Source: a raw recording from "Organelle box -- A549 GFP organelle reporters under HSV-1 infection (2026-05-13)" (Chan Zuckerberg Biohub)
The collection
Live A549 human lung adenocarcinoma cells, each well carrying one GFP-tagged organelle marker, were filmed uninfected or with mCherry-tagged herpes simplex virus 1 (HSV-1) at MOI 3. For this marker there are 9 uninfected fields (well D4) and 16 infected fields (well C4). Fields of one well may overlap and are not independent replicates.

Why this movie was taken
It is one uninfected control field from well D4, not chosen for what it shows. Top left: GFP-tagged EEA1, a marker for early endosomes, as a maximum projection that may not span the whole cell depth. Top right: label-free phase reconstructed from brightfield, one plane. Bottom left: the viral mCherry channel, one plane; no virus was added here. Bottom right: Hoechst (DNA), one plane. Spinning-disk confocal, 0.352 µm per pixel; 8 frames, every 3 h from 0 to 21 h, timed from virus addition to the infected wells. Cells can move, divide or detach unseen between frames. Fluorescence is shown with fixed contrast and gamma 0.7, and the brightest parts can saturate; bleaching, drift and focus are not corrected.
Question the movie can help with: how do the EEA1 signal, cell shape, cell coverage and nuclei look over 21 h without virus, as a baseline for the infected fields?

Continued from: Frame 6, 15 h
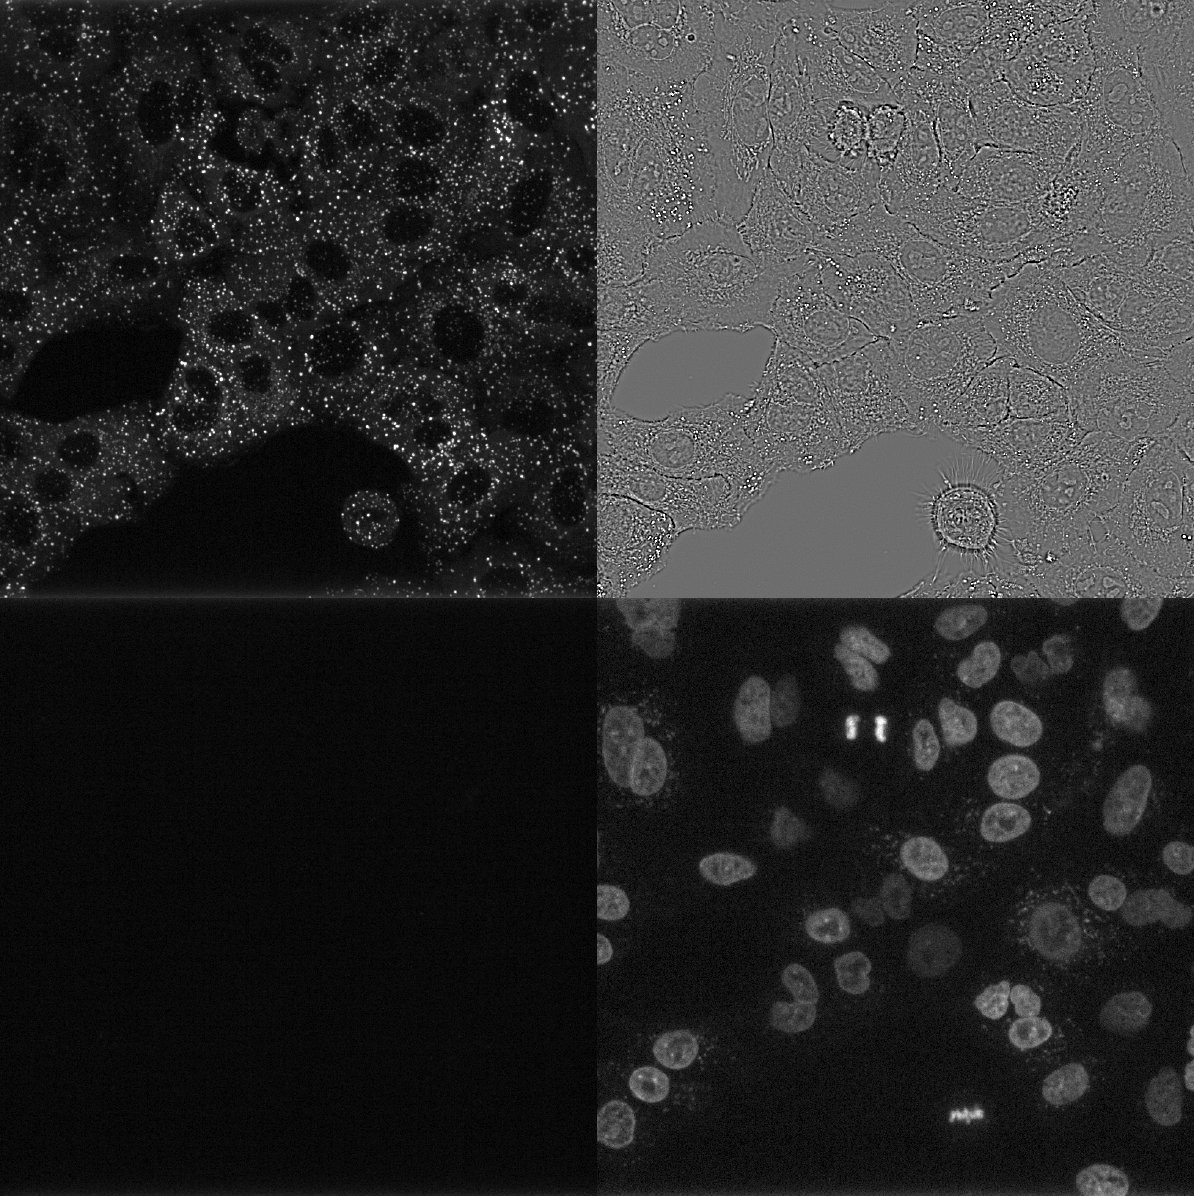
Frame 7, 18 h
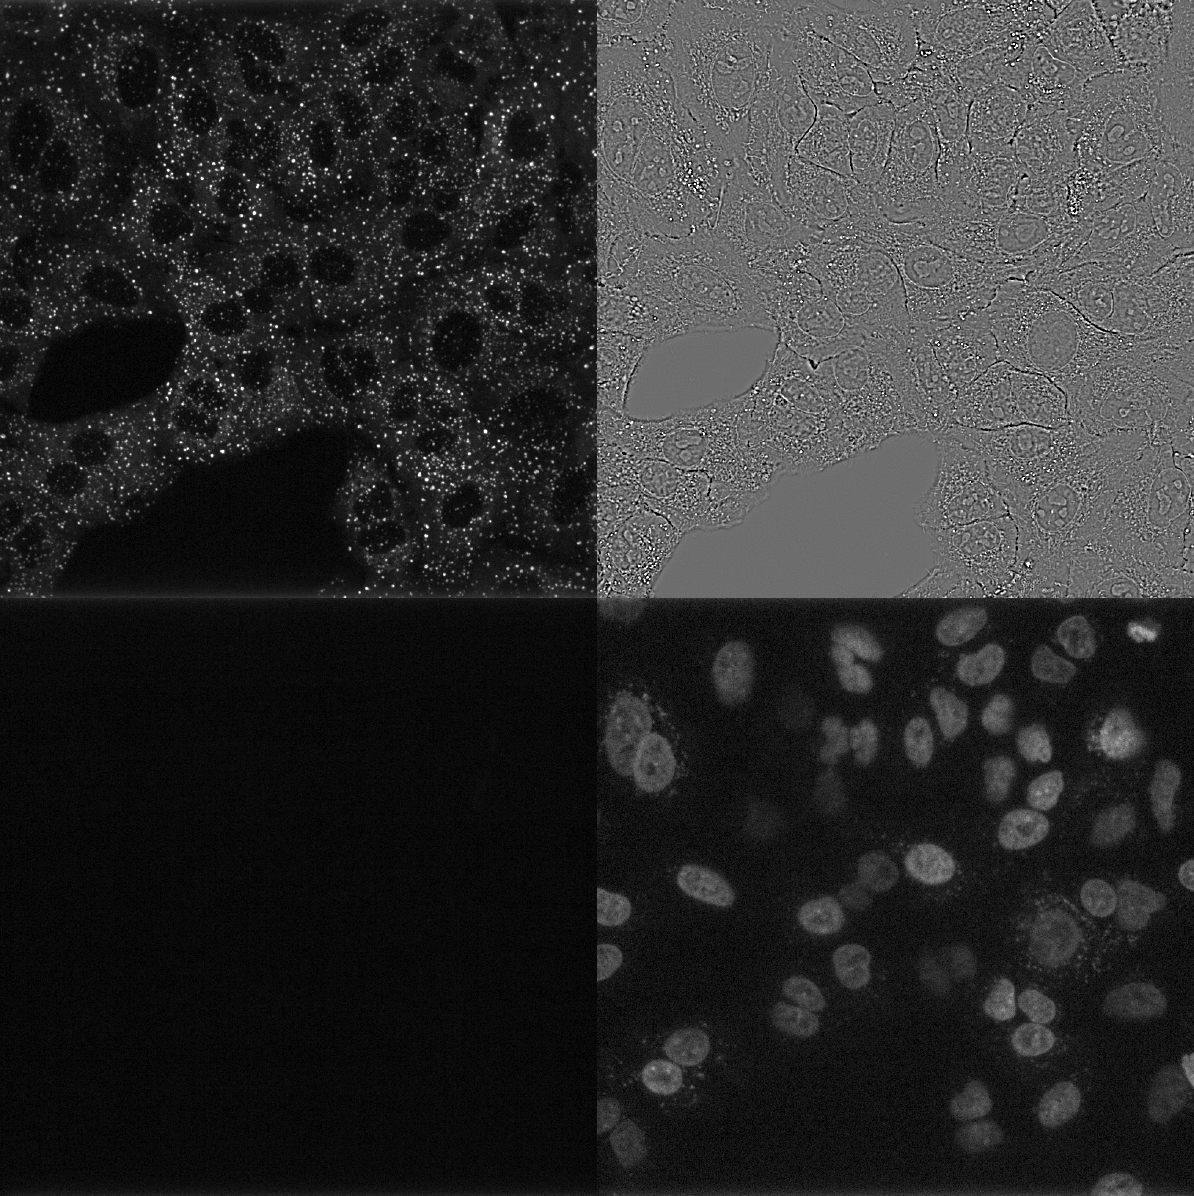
The sheet completes both divisions seen at 15 h. The metaphase cell beside the large gap has become two flattened daughters at the sheet's edge, divided by a phase boundary, each with a decondensed nucleus and EEA1 puncta. The anaphase pair has also respread: its nuclei are now small and lobed, and the surrounding gap has closed. So segregation, nuclear re-formation and readhesion all fit within one 3 h interval.

More cells have probably divided unseen: two bright oval nuclei right of centre are replaced by four smaller ones, and a large, dim central nucleus by two. At the upper right, another cell now holds a compact, bright chromatin mass, probably in prometaphase or metaphase. The small, lobed nuclei that followed the doubtful 12 h masses have enlarged and smoothed, further favouring successful division.

Early endosomes remain numerous and scattered, including in the new daughters, so repeated division has not collapsed this compartment. The viral channel stays dark.

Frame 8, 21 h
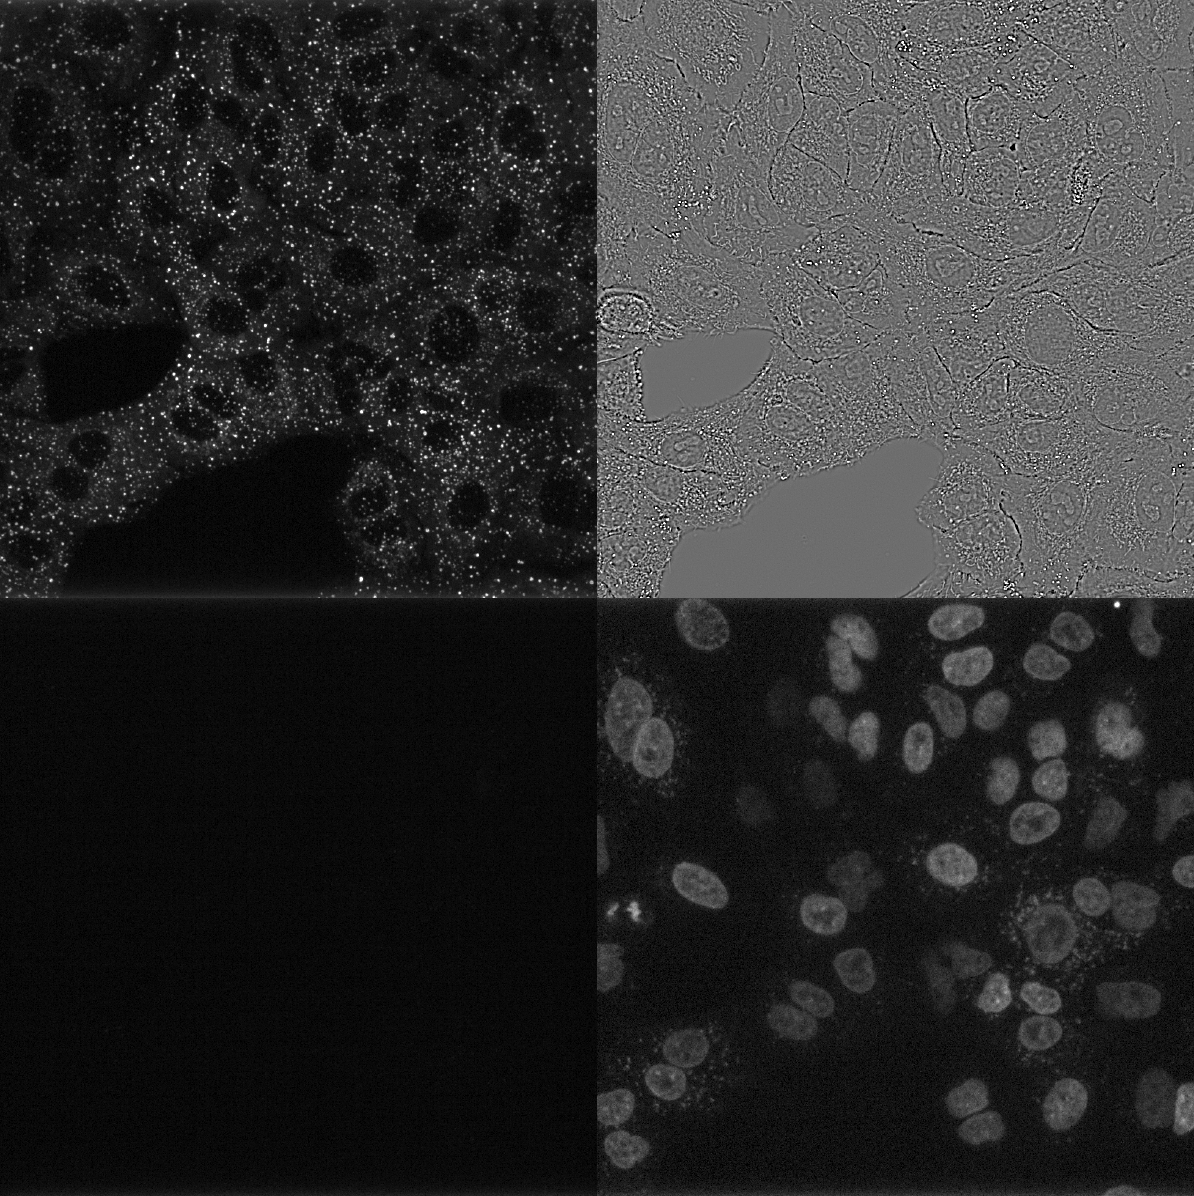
The sheet is still cycling at the end of the recording. At its left margin, beside the smaller gap, a cell has rounded up and its interphase nucleus is replaced by two compact chromatin masses within one outline. This fits early anaphase, but the masses are irregular and unequal, so misaligned chromosomes or a tilted spindle remain possible. The upper-right cell with condensed chromatin at 18 h has probably left mitosis: a flattened cell with one elongated, decondensed nucleus lies there, although I cannot identify a sister.

The upper-centre daughters' nuclei have enlarged and smoothed, as expected in early interphase, and an upper-left cell has migrated outward. The smaller gap has narrowed as its left-hand cells spread, while the larger one persists. Hoechst puncta are more conspicuous around several nuclei, another virus-independent change.

Early endosomes remain scattered, with no sustained collapse. The uninfected baseline is therefore a proliferating, motile sheet with variable nuclei, transient rounding and a dark viral channel.

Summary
A549 cells spread, migrate and divide while keeping a stable early-endosome population. EEA1 marks the early endosomes where incoming vesicles are known to fuse before their cargo is sorted. From 0 to 21 h these endosomes stay as many separate puncta outside the nuclei, about 7 per 100 µm² of cell area at both ends. At 3 h an isolated cell's protrusion briefly holds larger EEA1-coated vesicles, probably macropinosomes.

Around them the sheet proliferates. Single nuclei become pairs from 3 h, although those mitoses fell between frames; at 6 and 9 h three such pairs carry nearly the Hoechst signal of the nucleus they replace. Mitosis is caught directly at 12 h (late-stage pair left of centre) and 15 h (metaphase cell by the large gap, separated plates near the upper centre), with a probable early anaphase at the left margin at 21 h. The cells divided at 12 and 15 h have respread within 3 h, and their daughters carry EEA1 puncta.

By eye, about 40 nuclei at 0 h become about 55, partly perhaps through cells entering the field. Bare substrate falls from about 14% to 8% of the field, leaving two gaps: a small one that more than halves in area and a larger one that shrinks by about a fifth. I saw no clear cell death.

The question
The movie answers it partly. Without virus, EEA1 puncta stay scattered and coverage rises (0 versus 21 h). Cells are mostly flat, rounding mainly to divide (12, 15, 21 h). Nuclei vary from smooth to strongly lobed (0, 6 h), and lobing can resolve. The viral channel stays dark.

The EEA1 puncta are about 20% dimmer at 21 h than at 0 h, but no sparser and no more evenly spread. Three other uninfected fields of this well dim by about 14–20%, so bleaching, focus or crowding could be responsible, and a similar shift in infected wells would not by itself indicate virus. The drop in one infected field is of another order: bright puncta fall from about 8 to 1.4 per 100 µm² while cells retract. All the control fields come from one well and may overlap, and 3 h sampling misses endosome dynamics and many mitoses.

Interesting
1. Perinuclear Hoechst puncta build up most around the large nucleus right of centre, the oval nucleus near the centre, and the left and lower-left pairs, none of which visibly divided. Dye trapped in lysosomes may accumulate when division does not dilute it; mitochondrial DNA is the alternative. But the elongated nucleus above the small gap also stayed single and gained almost none, so lack of division is not enough. The pattern is fairly clear, the cause uncertain. Test with LysoTracker, a mitochondrial DNA label and lineage tracking.

2. The multilobed upper-right nucleus was probably followed by division (12 h) and lobed daughter nuclei (15 h) that later smoothed. Unusually faint EEA1 puncta in this cell at 9 h and in the dividing bodies at 12 h support the link. Lobing may therefore be compatible with cycling and partly repaired by envelope re-formation. Confidence is moderate, since lineage is inferred. Test with lamin and histone reporters every few minutes.

3. EEA1 puncta looked dimmer than usual in the 15 h metaphase cell and the 21 h early-anaphase cell, both compared with the same cells 3 h before, but were as bright as in interphase neighbours in the 12 h telophase pair. EEA1 binding may fall in early mitosis and recover by telophase, or rounding may lift endosomes out of the imaged depth. In other cells, EEA1 endosomes lie mainly in the mitotic cytoplasm rather than on the spindle (PMC6163544). Confidence is low, with so few cells. Test with full-depth stacks and a second endosome marker.

